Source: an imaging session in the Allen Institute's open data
# Fifteen cells that listen to the neighbourhood: a motor cortex circuit during single-neuron control

When one excitatory neuron in this patch of mouse motor cortex was made to fire, almost none of its neighbours followed. The exceptions were nearly always the same cells. Fifteen of 407 neurons received 95% of the detectable excitatory links, and one of them answered 30 of the 100 cells tested. I call them hubs. They behave like somatostatin interneurons, inhibitory cells that pool local excitation, although nothing here labels them as such.

The hubs turned up again when the mouse earned water by activating one chosen neuron. That neuron's bursts were the centre of a repeated sequence: a group of "lead" cells rose, the brain shifted as if the mouse had moved, the chosen neuron switched on, and all fifteen hubs joined in. About a quarter of all neurons rose with the burst, but the hubs were among the strongest. So the few cells singled out by stimulation were also heavily engaged by the animal's own behaviour.

## The circuit and the experiment

Layer 2/3 of motor cortex contains excitatory pyramidal neurons and several kinds of inhibitory interneuron. Work in other cortical areas shows that a single pyramidal spike can fire parvalbumin interneurons but has little effect on other pyramidal cells or on somatostatin cells (Jouhanneau and colleagues, 2018). Synapses onto somatostatin cells strengthen during a rapid train, however, so one bursting pyramidal cell can recruit them and thereby inhibit its neighbours (Obermayer and colleagues, 2018). Somatostatin cells and a third class, the VIP interneurons, inhibit each other (summarised by Millman and colleagues, 2020).

This session comes from a five-month-old female mouse in her seventh training session. Neurons 150 µm deep in primary motor cortex were imaged 58 times a second, and the 407 followed here favour those with visible activity. A virus delivered a calcium indicator to neurons regardless of type, while the light-gated channel ChRmine was genetically directed to glutamatergic cells. Light should therefore drive excitatory cells, but interneurons can be seen responding. Activity is given as the percentage change in a cell's fluorescence. Distances assume cell bodies about 15 µm wide, since the recorded scale appears too large by a factor of two.

The hour began and ended with a map. One hundred target cells were lit one at a time for 62 ms, every 0.6 s, about 20 times each per map. Ninety-seven responded in both maps, typically tripling in brightness. A flash also drove, on average, one immediate neighbour, so only effects more than 50 µm away count here.

Between the maps came four minutes of rest, an 11-minute task, and another rest. In the task, one "conditioned" neuron's activity moved a water spout toward the mouse, with ten seconds allowed after a tone. Mice generally learn this within minutes (Daie and colleagues, 2026, preprint). This one succeeded from the second trial, won 47 of the first 51 trials, and then only 2 of the last 12.

## What one neuron does to its neighbours

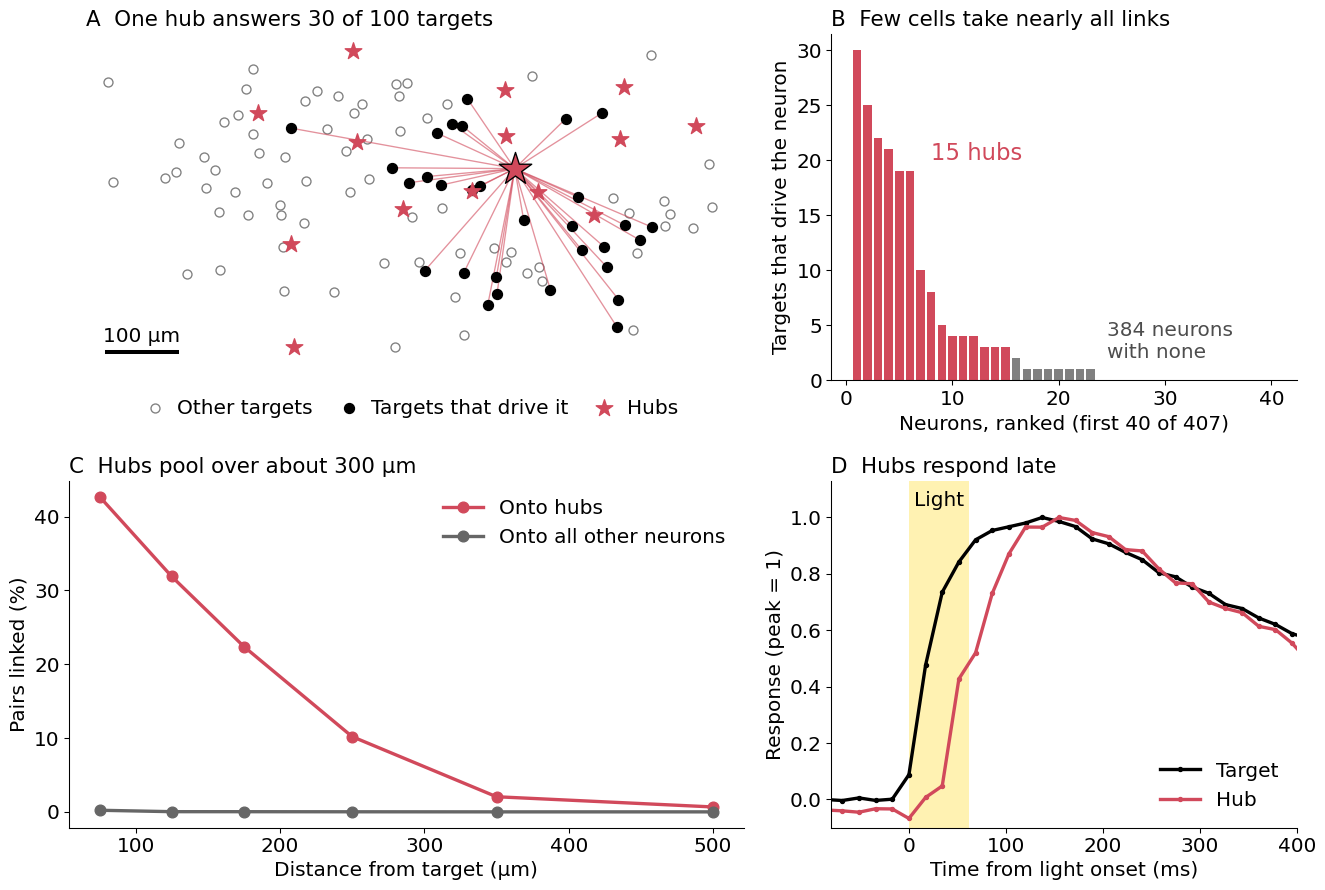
**1. Excitation converges on a few cells.** A link here means that a target significantly excited a distant cell in each of the two maps. Among 39,624 pairs there were 189 links, against about four when the same test was applied to rest. The 15 hubs, defined as cells with at least three links, received 180 of them, and six hubs received 136 (panels A and B). The first map alone identified the same cells. Fifteen is a minimum, since five mostly fainter cells outside the 407 also qualified.

Each hub drew on a broad territory (panel C). A target drove a hub in 43% of pairs at 50–100 µm, 22% at 150–200 µm, 10% at 200–300 µm and 2% at 300–400 µm. A typical link raised the hub's fluorescence by 36%. For all other neurons within 200 µm of a target, fewer than one pair in a thousand was linked.

The hubs were not simply the easiest cells to see. The 60 other cells with the clearest activity had three links among them. Fifty-eight targets, presumably pyramidal cells, could be watched while other targets were lit, and they received no links in 5,559 pairs. Nor was the response background glow: 182 of the 189 links held whether or not the surrounding tissue's signal was subtracted. Weak connections between pyramidal cells surely exist, but imaging misses input that fails to cause spikes.

Targets differed too. Thirty-two drove no hub, while one drove eight. The number of hubs nearby partly predicted this (rank correlation 0.53), but the size of a target's own response did not (0.08). From a single flash, the hubs alone identified which of the 100 targets had fired 12% of the time, where chance is 1%. Six hubs managed 11%, and 369 ordinary cells together only 1.5%.

Timing suggests the mechanism (panel D). Targets reached half their peak about 20 ms into the flash, and hubs at about 65 ms, as the light ended. Stray light is an unlikely cause, since even weakly driven cells beside the beam took only about 30 ms, and one ordinary synapse adds only milliseconds. A delay of roughly 45 ms fits a synapse that needs several spikes to build up strength. Delay, heavy convergence and rarity all point to somatostatin cells. One hub is doubtful: it lay at a stimulation site and responded as if directly driven, so it may be two overlapping cells.

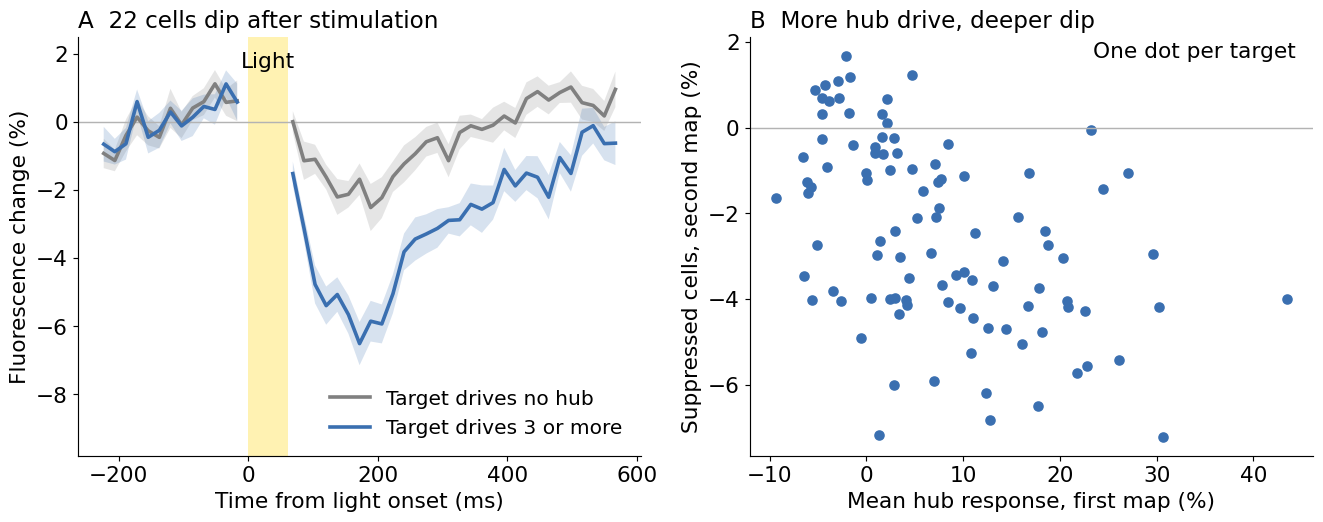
**2. Suppression follows, and grows with hub recruitment.** Twenty-two other cells dimmed reliably after stimulation in both maps. After targets that drove three or more hubs, their fluorescence fell by about 6%, with the trough at 170 ms, and largely recovered by half a second (panel A, which omits the moments of illumination). Averaged over the 0.3 s after the light, the dip was 4.2% for those targets and 1.2% for targets that drove no hub. It faded with distance and vanished beyond 500 µm. The surrounding tissue barely changed, and the remaining neurons dipped by less than 1% on average.

A target's hub recruitment in the first map predicted the suppression it caused in the second (panel B; rank correlation −0.50). The relation survived allowance for distance, position and the target's own response (−0.37).

The probable route runs from pyramidal cell to hub to suppressed cell. The hubs were never tested as a source, though, and repeats of one target showed only a faint relation between hub response and dip (−0.09). Unseen interneurons, including parvalbumin cells, may carry much of the inhibition. Only cells that are already firing can show a dip, so 22 is probably an undercount.

## What the circuit does to earn water

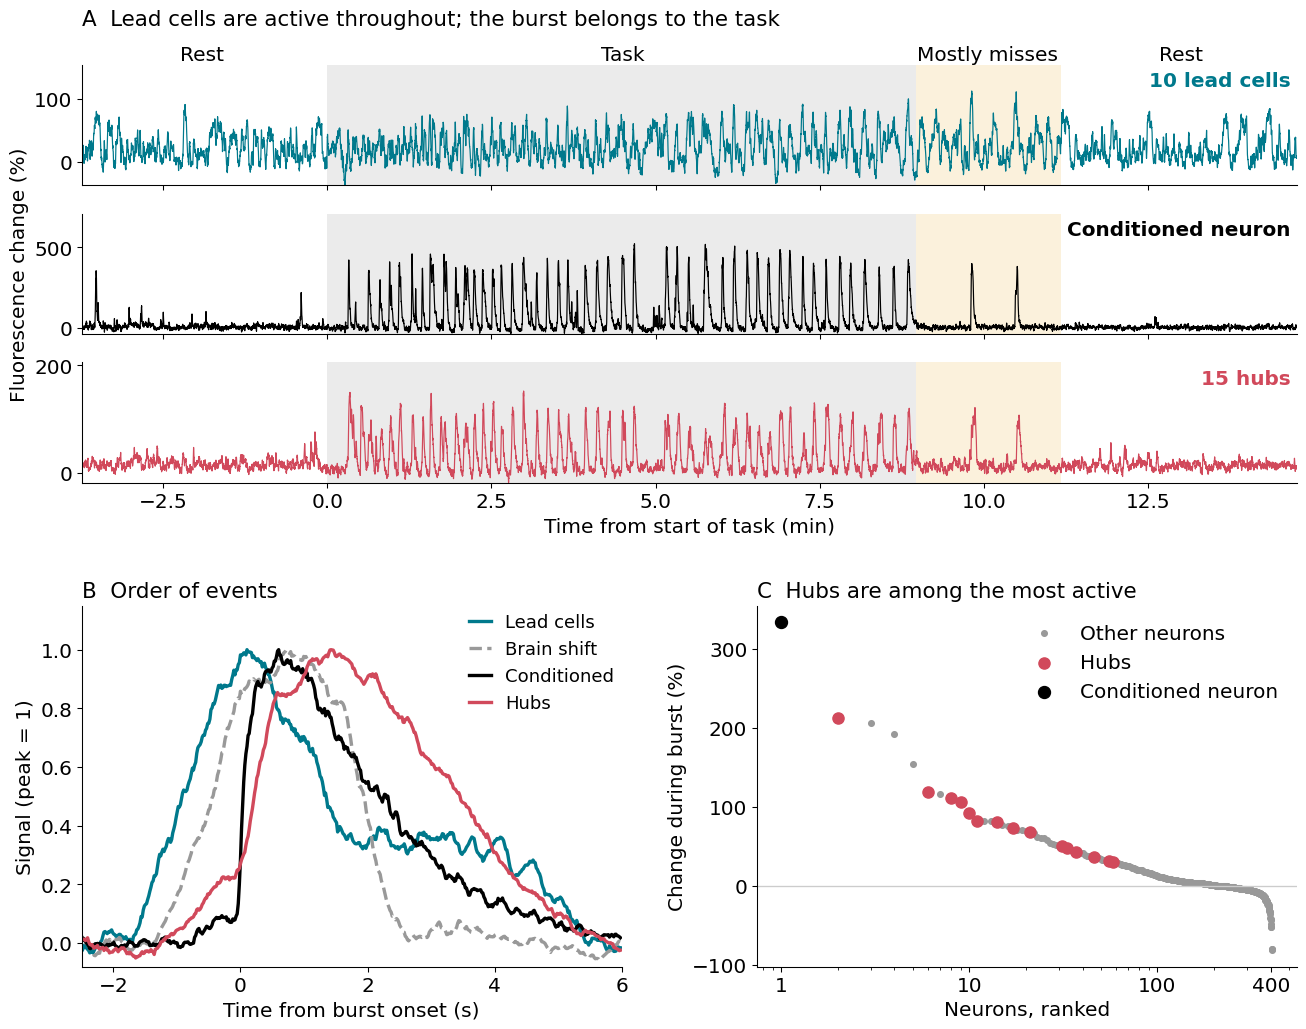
**3. The conditioned neuron bursts in company, and every hub takes part.** The conditioned neuron spent 2% of the first rest above twice its baseline brightness, and 29% of the successful part of the task (panel A). It worked like a switch. It stayed quiet for a median of 3.2 s after the tone, climbed to half its peak in about 0.1 s, and reached a rise of about 460%. Across 46 cleanly timed bursts the peak varied by only 11%. One burst usually delivered the spout.

It was the most strongly activated cell in the field, but 26% of neurons rose with it and 18% fell, the weakest perhaps only because the tissue moved. All 15 hubs rose, by a median of 73%, compared with fewer than half of the 60 clearest other cells. Hubs held six of the top eleven places (panel C). They reached half their peak 0.2–0.4 s after burst onset, as the spout began its approach. Pairs of hubs were nearly independent at rest, with correlations of 0.04–0.06, but reached 0.46 in the task, about half of it from sharing the bursts.

The simplest account is that hubs sum the firing of many pyramidal cells that burst together. The conditioned neuron alone cannot explain it. Hubs almost 600 µm away took part, and its brief transients before the task left the hub average unmoved. Hubs also rose almost fully in three of four bouts of licking that began without a burst. Licks registered only once the spout was in reach, so hubs may partly follow the spout's approach or early attempts to lick. Identified somatostatin cells in deeper layers of motor cortex show similarly synchronous activity while mice learn to press a lever (Lee and colleagues, 2026).

**4. Other cells announce the burst, and the body probably moves.** Eighty-nine neurons rose before the conditioned neuron did. Between 1 and 0.5 s before onset, the best single cell distinguished an approaching burst from ordinary waiting with a score of 0.85 on held-out trials, where 0.5 is chance and 1 is perfect. Ten selected cells scored 0.95, and 100 random cells 0.91. The conditioned neuron itself scored 0.54. A second earlier still, no set of cells beat chance.

Ten of the early risers were among the 22 cells suppressed by stimulation, and I define these as the lead cells. Early rising was not clearly more common in suppressed cells than in other active neurons. What sets the ten apart is that they act as a unit even at rest, with correlations near 0.4, against an average below 0.1 for other clearly active early risers. They reached half their peak 0.7 s before the burst. The order of lead cells, conditioned neuron, then hubs held in 42 of 46 bursts (panel B).

The edge of the image showed that the brain shifted during 44 of those bursts, reaching half its excursion about 0.4 s before onset. The shift alone predicted a burst with a score of 0.78, so the early risers may report a movement already starting. The conditioned neuron may be part of that movement's command or its sensory consequence. The shift is unlikely to have manufactured the burst: the neuron's response was about the same with the smallest and largest shifts, and it stayed quiet through 16 of 19 shifts at rest or after performance collapsed, though most of those were briefer. Hub responses grew somewhat with the shift, so some of their signal may reflect movement.

My guess is that the lead cells are VIP interneurons, which would explain their shared activity around movement and their suppression when hubs fire. But a simple story in which they silence the hubs and release the burst fails. Hubs crept upward during the lead-in, and they answered stimulation equally well whether lead cells were active or quiet.

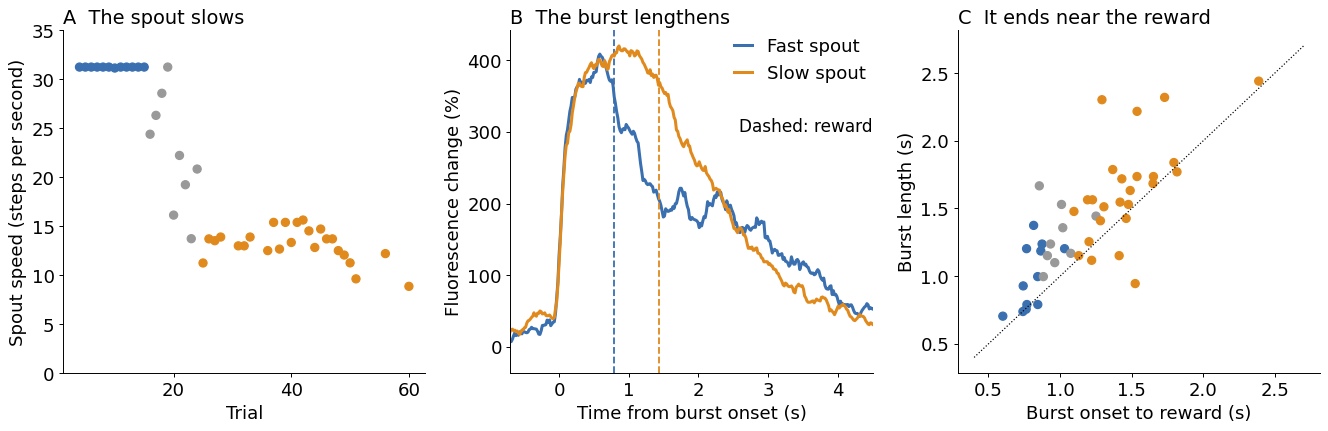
**5. When the task got harder, the burst got longer.** Between trials 16 and 25, the spout slowed from 31 to about 13 steps per second, although the neuron was just as bright (panel A). The experimenter probably raised the brightness needed for full speed. The time from burst onset to reward grew from 0.8 to 1.4 s.

The neuron's peak rose only about a tenth. Its burst, measured until it fell to 70% of that peak, lengthened from 1.0 to 1.6 s (panel B). It reached that point a median of 0.15 s after the reward, then tailed off over about two seconds. Its length tracked the wait for reward across trials (panel C; correlation 0.77), and within the slow trials alone (0.62). Part of this is built in, since a burst must last long enough to bring the spout. But one burst that began too late to finish its trial stayed high for more than three seconds, running into the next.

The lead cells also held on, falling as the spout arrived. One second into the burst they were 13% above baseline with the fast spout and 58% with the slow one, although half of that gap was already present at onset. The hubs were equally active in both cases, so their inhibition is unlikely to be a timer that ends the event. More probably the mouse sustains an action until the spout arrives, and that feedback shuts it off. The neuron or its indicator may already have been near its ceiling, leaving duration as the visible adjustment. Because the slow trials came later, practice and fatigue could also contribute.

## What carried over

**6. Outside the task, the sequence stalls at its first step.** Lead cells surged by 50% or more 47 times during the two rests. Only six surges came with a brain shift, and only one was followed within two seconds by a burst of the conditioned neuron. During successful performance, 38 of 45 surges that began while it was quiet were followed by a burst, where chance would give about 12. A shift also accompanied 38 of them. More broadly, the pattern of correlations among neurons was similar between the two rests (0.61) and only partly shared with the task (0.2–0.3).

Failure at the end of the task resembled rest. The wait from tone to burst had already grown from 2.2 s in early trials to 4.7 s in trials 36–51. In all ten late misses the conditioned neuron produced no burst, although lead cells kept surging and the brain occasionally shifted. The two late successes had full-sized bursts with full hub responses. The circuit could still produce the event but seldom started it, perhaps because the mouse was sated or discouraged.

Lead activity thus looks like a general signal, possibly of arousal. Whether a burst follows may depend on the mouse making a particular sustained movement, since shifts lasted about 2 s with a burst and typically 0.6 s at rest or in late misses. The maps do not reveal the source of the drive. None of the 100 targets detectably excited the conditioned neuron, but that was true of nearly every cell.

**7. The hub map outlasted the task.** The strengths of 1,474 target–hub pairs correlated at 0.85 between the two maps. Half-sets of repeats agreed almost as well across the task (0.76) as within a map (0.79). Apparent changes in individual pairs barely replicated once each hub's overall responsiveness was allowed for.

The links showed little adaptation over seconds. In the six main hubs, being driven 0.6 s earlier changed the next response by 1 ± 4%. Over the hour, the average link fell from 51% to 43%, but the targets' own responses fell too, and the image dimmed by about 30% during the first map. During the second map, when brightness was steady, both were nearly constant. The decline cannot be credited to learning.

Nor did reward leave the conditioned neuron more active. It tripled in brightness 20 times in the 23 minutes before the task and five times in the 25 minutes after, while smaller transients continued. Dimming alone is an unlikely cause, since other active cells showed no general fall, but a change in the animal's state could be. Daie and colleagues found learning-related changes in connectivity by stimulating groups of cells across days. This session does not contradict them: the mouse succeeded almost at once, the conditioned neuron was not a target, and only strong links were visible.

## What the session suggests

In this one mouse, the strong, visible output of a single excitatory neuron went to a few hub cells and was followed by local suppression. Controlling a single neuron engaged those same hubs, within an event that showed first in other cells and lasted until it paid off. The mouse seems to have found an action that included the chosen cell, and to have held it until the spout arrived. That the hubs are somatostatin cells is a reasonable inference, and that the lead cells are VIP cells is a guess. Labelling both classes, and filming the limbs and tongue, would test the account directly.

